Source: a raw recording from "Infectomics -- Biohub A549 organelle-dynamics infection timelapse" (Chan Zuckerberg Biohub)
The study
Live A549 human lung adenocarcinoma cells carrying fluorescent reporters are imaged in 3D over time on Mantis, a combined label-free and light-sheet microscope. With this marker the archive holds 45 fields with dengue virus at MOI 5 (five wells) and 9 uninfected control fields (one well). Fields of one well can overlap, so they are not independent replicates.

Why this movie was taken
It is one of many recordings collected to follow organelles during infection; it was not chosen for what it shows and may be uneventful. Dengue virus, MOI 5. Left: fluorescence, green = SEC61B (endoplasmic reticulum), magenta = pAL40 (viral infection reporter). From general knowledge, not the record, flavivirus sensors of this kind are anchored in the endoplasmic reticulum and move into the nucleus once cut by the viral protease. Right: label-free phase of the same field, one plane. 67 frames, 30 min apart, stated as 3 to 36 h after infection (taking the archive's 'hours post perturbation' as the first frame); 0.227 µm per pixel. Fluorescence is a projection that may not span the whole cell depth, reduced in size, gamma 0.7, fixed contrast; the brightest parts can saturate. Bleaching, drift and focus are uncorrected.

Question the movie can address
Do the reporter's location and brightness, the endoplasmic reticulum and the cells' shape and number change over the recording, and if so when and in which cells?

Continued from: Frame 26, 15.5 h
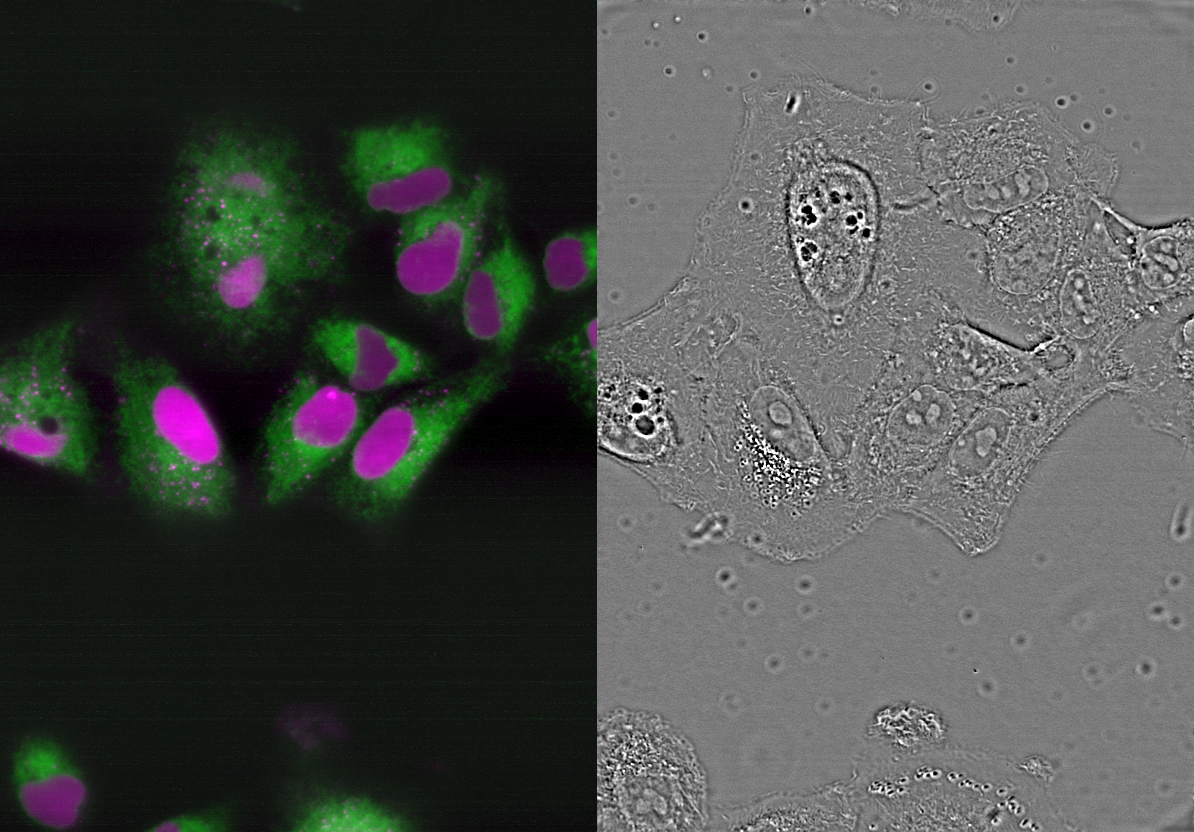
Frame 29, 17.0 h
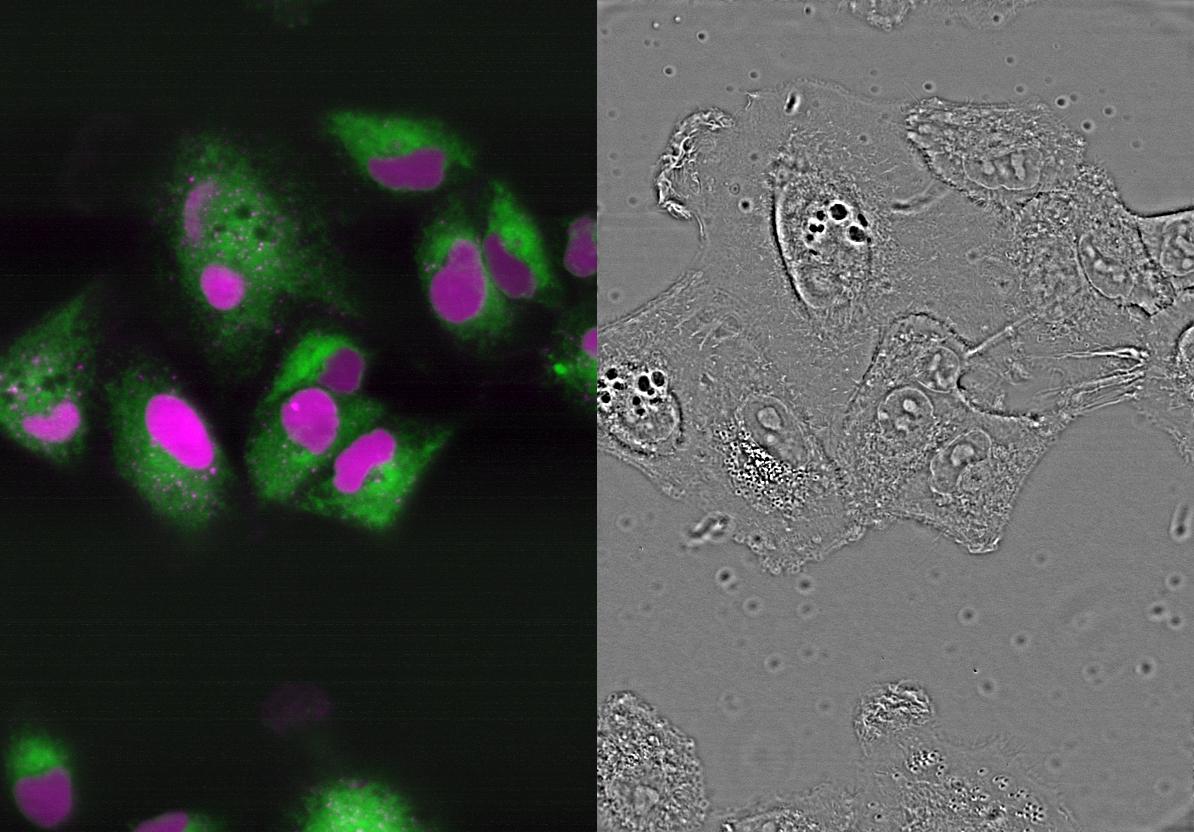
The binucleate cell's reporter loss now looks largely reversible, which favours changed depth or masking over permanent leakage. Its lower nucleus regains pAL40 from 16 h and is compact and bright by 17 h. The upper nucleus is undetectable at 16 and 16.5 h, then returns as a dim crescent at the edge of the vacuole-filled dome, probably displaced or squeezed by it. The cell still builds a large ruffle at 17 h, so its motile machinery is working.

Junctions on the island's right side are remodelling. A cell at the far right reaches in at 16 and 16.5 h, then pulls back, leaving fibres and a gap by 17 h; SEC61B fragments mark the thin strand at 16.5 h. The right-hand smaller neighbour withdraws its long tail, and its nucleus bends as ER gathers alongside.

Reporter keeps accumulating in the later responders. The granular cell's nucleus has more than doubled since 12 h and now clearly belongs among the responders. Of the SEC61B-rich daughters, the one beside the smaller neighbours rises slowly while its sister stays level, so inheritance alone no longer covers the first. The droplet-rich nucleus remains very bright, at the top of the displayed range. None rounds up or dies.

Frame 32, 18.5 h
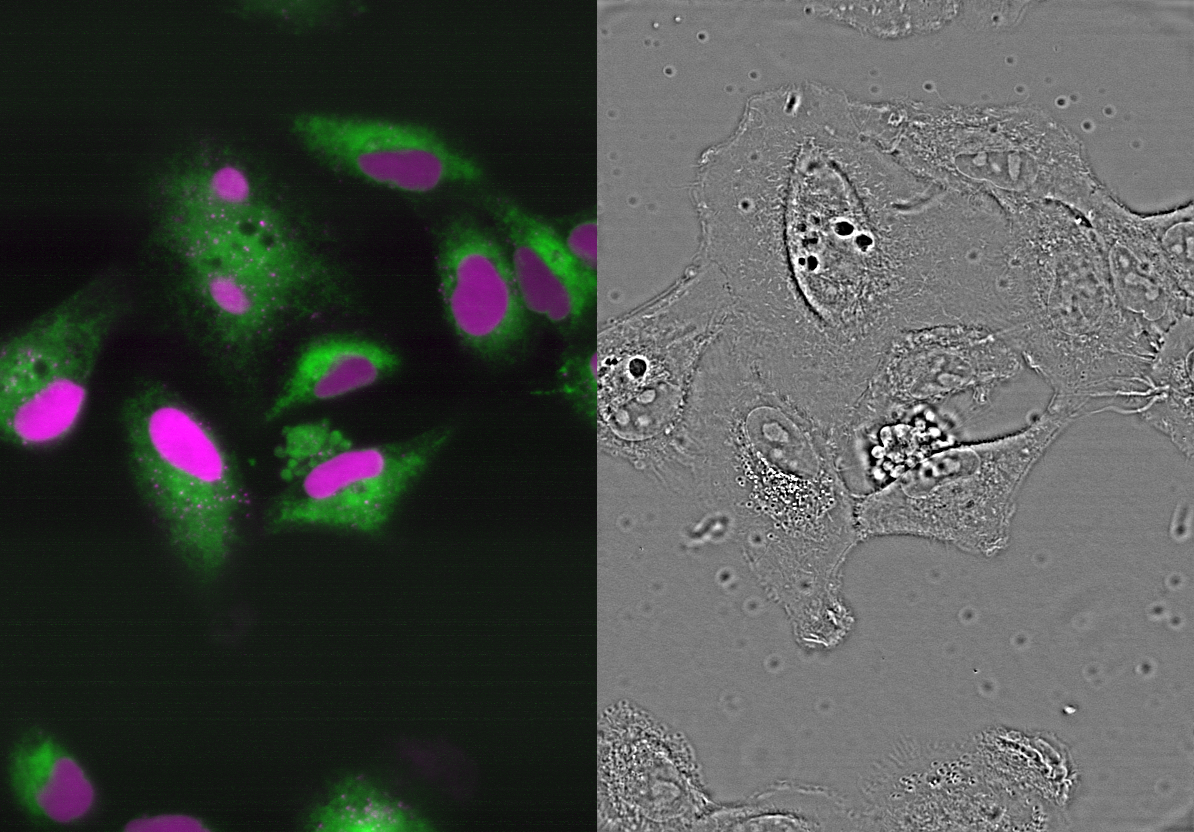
One of the two smaller pAL40-bright neighbours, the left-hand one, is the first cell here to die, probably by apoptosis. At 18 h it is still attached, with a bright, flattened nucleus and its SEC61B domain drawn in. By 18.5 h it is a refractile cluster of blebs containing SEC61B, and its nuclear pAL40 is gone. Envelope failure or nuclear breakdown would disperse the reporter, though displacement in depth is possible. The smooth rounding of the earlier mitoses makes division unlikely. Its early reporter response fits virus-induced death, but the more strongly labelled droplet-rich cell survives and extends a ruffle-tipped protrusion, so nuclear signal alone does not predict death.

The binucleate cell's upper nucleus nearly vanishes at 18 h, then returns compact at the dome's far end by 18.5 h, strengthening the case for displacement or masking. The left-edge nucleus fills out and brightens as the vacuoles beside it diminish, so uncovering may contribute. The SEC61B-rich daughter beside the corpse remains dimmer than the strong responders but has gained over a third since its nucleus re-formed, whereas her sister has not, so continued cleavage may differ between the two.

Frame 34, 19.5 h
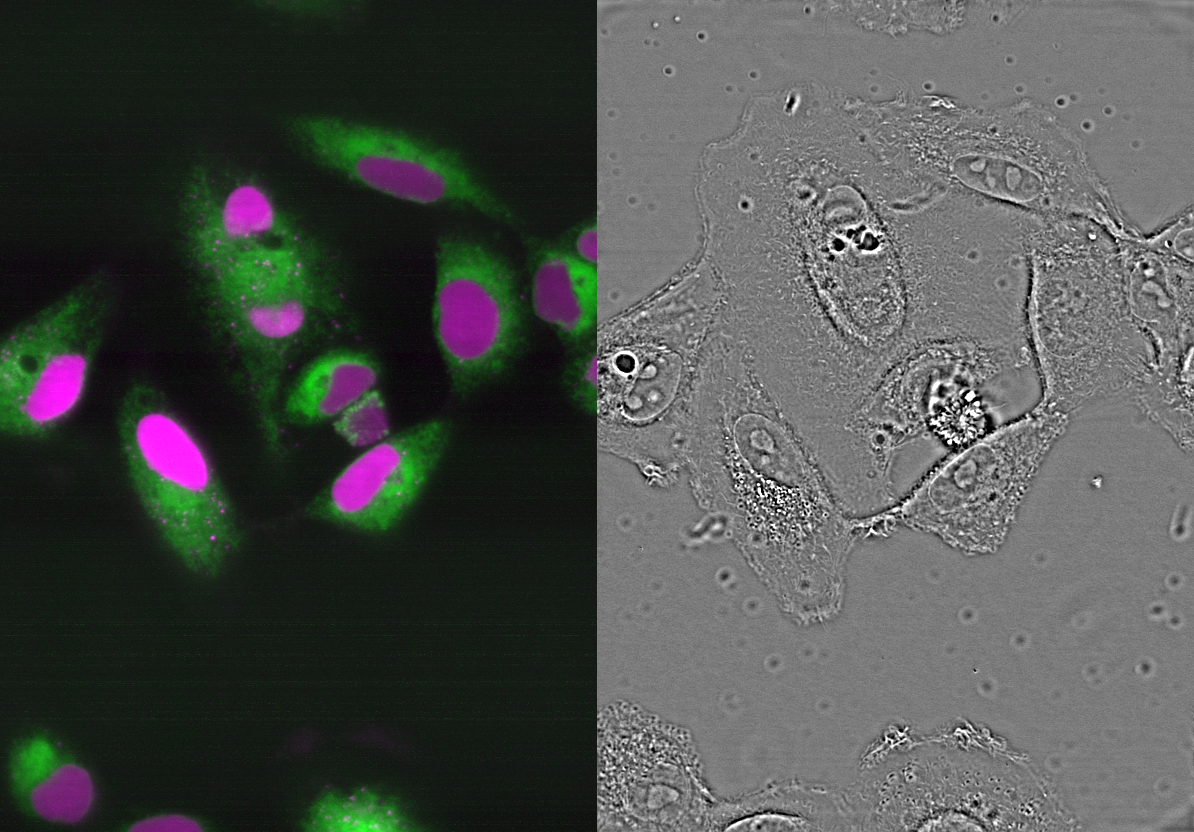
The dying cell has condensed from a cluster of blebs into a compact, refractile corpse by 19.5 h, as in late apoptosis. Its SEC61B is now fragments around a body of dim pAL40, faint at 19 h and clearer half an hour later. This weakens my suggestion that its nuclear reporter had dispersed: a shrunken nucleus may have sat out of the projected depth, although collapsed cytoplasm holding leaked reporter could look similar. The corpse lies against the SEC61B-rich daughter, whose nucleus and ER curve beside it. Engulfment is possible, but so is simple pressing. The surviving smaller neighbour stays attached and bright, with a thick, concave edge facing the gap.

The binucleate cell recovers further. Its upper nucleus grows and brightens stepwise while the lower one broadens, and its vacuoles gather into fewer beside the upper nucleus, again favouring displacement or masking over leakage.

The droplet-rich cell withdraws its ruffle but keeps its very bright nucleus. No new cell joins the response.

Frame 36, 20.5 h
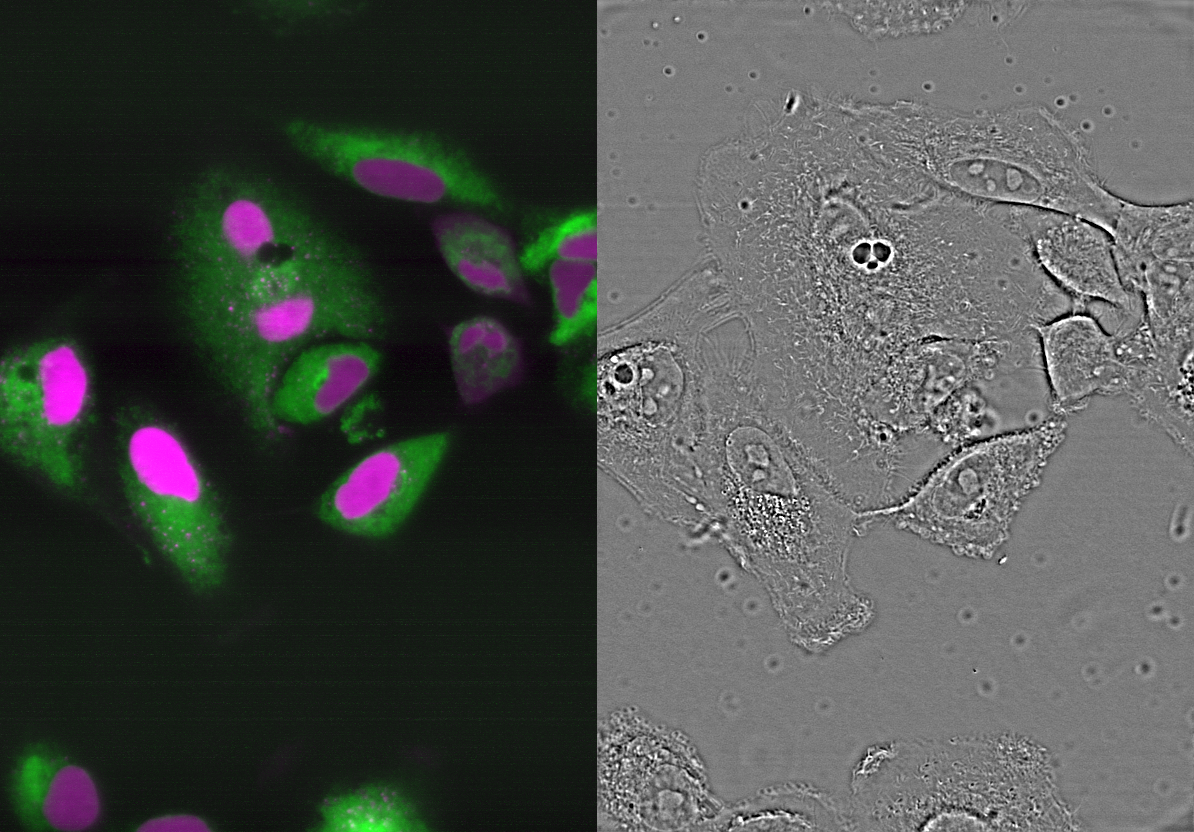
A third island cell divides: the formerly granular cell on the right, which had filled its nucleus with reporter later than its neighbours. That nucleus, intact at 19.5 h, gives way by 20 h to diffuse cytoplasmic pAL40 and irregular reporter patches threaded by SEC61B. By 20.5 h two smaller cells stand apart, each holding a pAL40-positive nucleus. Envelope breakdown and re-import explain this, but cytoplasmic reporter remains visible in both, so recovery looks incomplete. The mother shrank to a polygon, without a smooth round stage in these frames, and the lower daughter's nucleus is lobed. That may be ordinary late-mitotic reassembly or uneven chromosome segregation; later shape should tell.

The binucleate cell relaxes: its dome loses its sharp border, SEC61B spreads outward again and the lower nucleus brightens, strengthening the case for reversible displacement or masking.

The corpse loses its pAL40 body by 20 h and becomes less refractile, leaving SEC61B fragments. It is probably breaking down, though its reporter could have left the projected depth. The droplet-rich and left-edge nuclei remain very bright.

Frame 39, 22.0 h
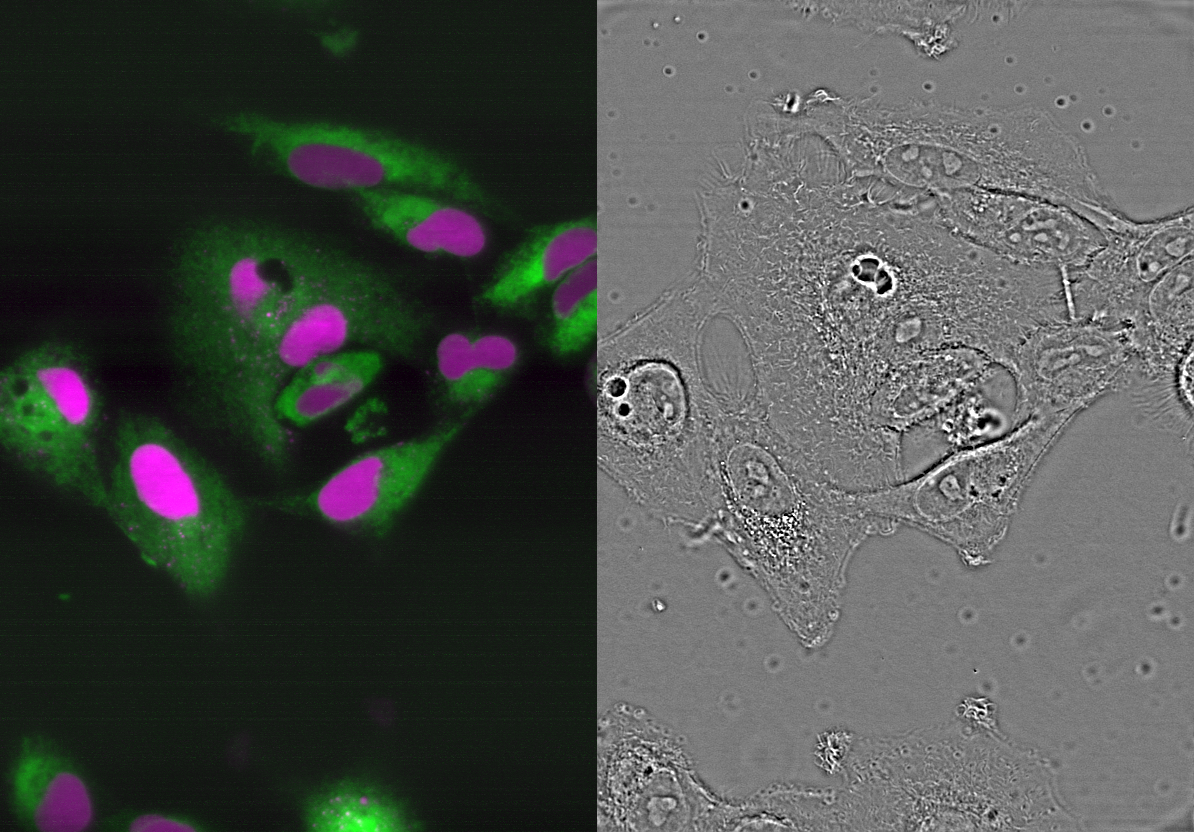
The newly divided pair on the island's right completes mitotic exit by re-importing its reporter. At 20.5 h pAL40 was still in both cytoplasms; by 21 h it is cleared into the nuclei, and by 22 h both cells have spread. A straight, thin strand spans the gap between them from 21 h, perhaps an intercellular bridge, though a retraction fibre could look alike. The lower daughter's nucleus stays two-lobed after its sister's has filled out. Persistence weakens simple late reassembly and leaves missegregation or mechanical constriction open.

The SEC61B-rich daughter beside the corpse deforms progressively: ER indents its nucleus, making it C-shaped by 21.5 h and leaving mainly a narrow pAL40 strip by 22 h. ER folding into or over the nucleus probably masks reporter, and early damage is possible. The corpse's SEC61B fragments remain outside the cell's ER, so engulfment is still unproven.

In the binucleate cell, vacuoles encroach again on the shrinking upper nucleus while the lower stays broad and bright. No further cell visibly dies.

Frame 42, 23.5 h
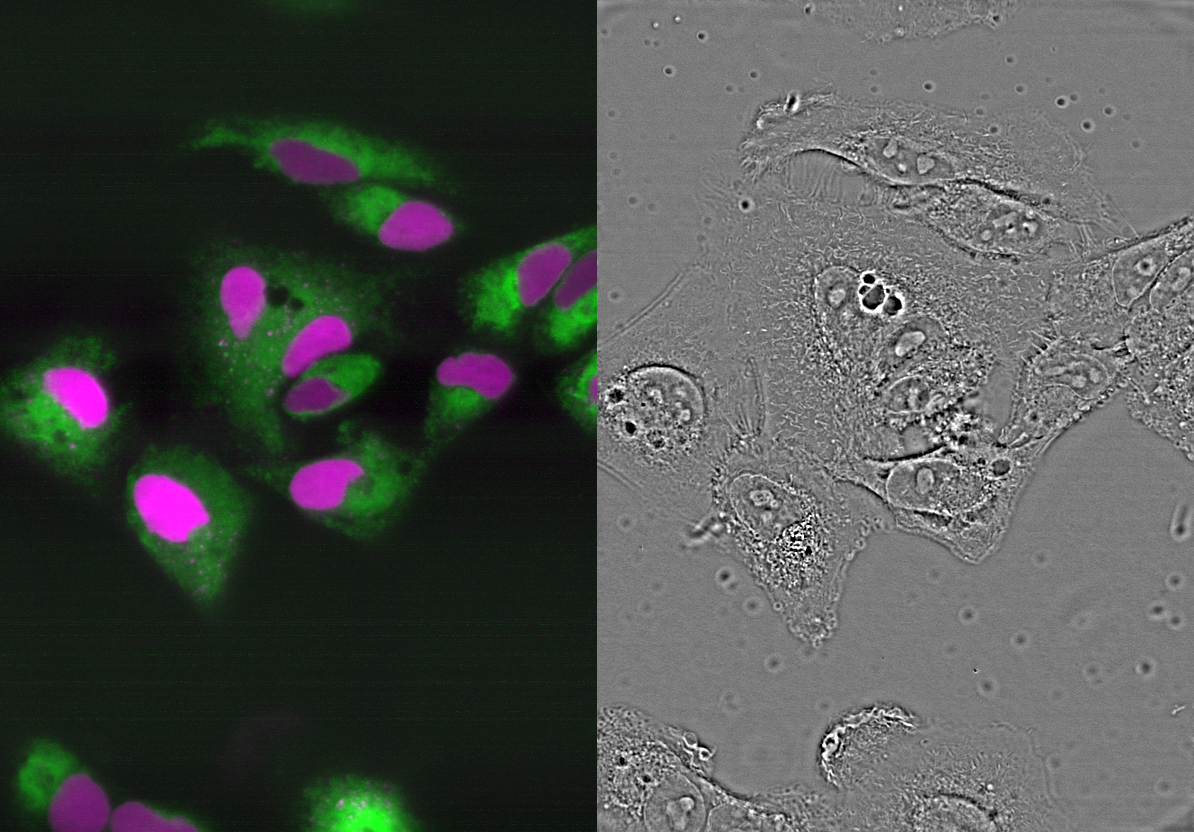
Several distorted nuclei recover their shape, so constriction by surrounding ER and cytoplasm explains them better than lasting damage. In the SEC61B-rich daughter beside the corpse, the narrow pAL40 strip fills out into a compact oval by 23 h, though ER still crowds one side. The lower daughter of the third division loses its two-lobed waist between 22.5 and 23.5 h, which weakens my missegregation suggestion. The strand to its sister is gone by 22.5 h. The binucleate cell's upper nucleus also broadens and brightens as its SEC61B domain draws inward, again favouring displacement or masking over leakage.

The corpse loses most of its SEC61B fragments between 22.5 and 23 h. The pAL40-bright cell below it pulls in its tail, and ER notches its nucleus; it may be taking up debris, but no fragment is seen inside.

At the right edge, a partly visible cell is rounded and blebbing with diffuse pAL40 at 22.5 h, then spread ER and a pAL40-positive nucleus appear there by 23.5 h, so division is probable. The droplet-rich and left-edge nuclei remain brightest.

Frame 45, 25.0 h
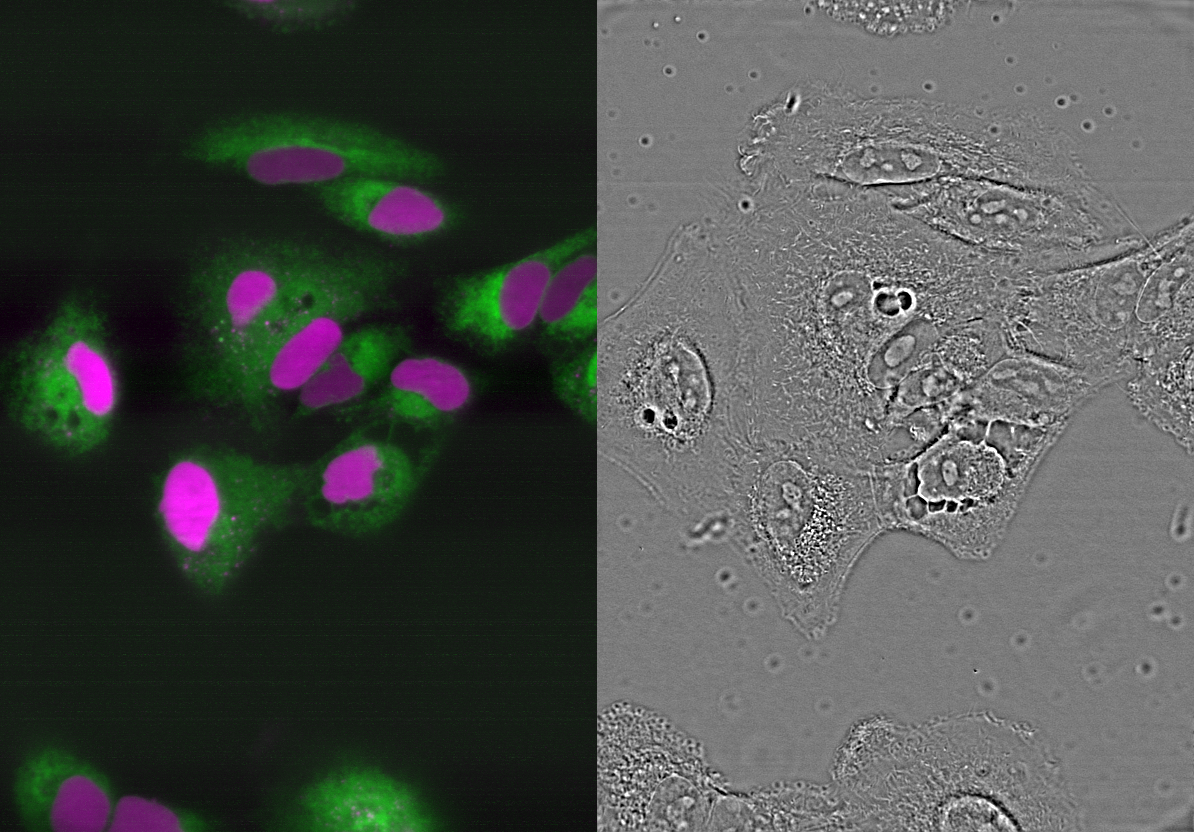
The pAL40-bright cell below the corpse begins severe but still local vacuolation. By 24 h, gaps open between its perinuclear cytoplasm and its spread edge. By 25 h they form a moat of vacuole-like spaces around a compact, sharply bounded centre, and SEC61B is left as thin strands between ER-free holes. Its nucleus shrinks, dims somewhat and becomes notched. Macropinocytic swelling, debris uptake or virus-related stress could each do this. The binucleate cell recovered from a similar state, so this need not be death, and the cell remains attached.

The gap left by the corpse closes as the right-hand third-division daughter moves in and spreads against its neighbours by 25 h. The refractile debris leaves the gap but does not vanish: granules remain against or over the SEC61B-rich daughter at 24.5 and 25 h, now almost without SEC61B signal. She may have taken it up or may merely lie beneath it.

The SEC61B-rich daughter slides against the binucleate cell's lower nucleus, and its own nucleus is pinched at 24.5 h, then angular. The left-edge nucleus narrows to a curved strip by 25 h but stays at the top of the displayed range, so compression or rotation fits better than any large reporter loss. No new cell clearly joins the response.

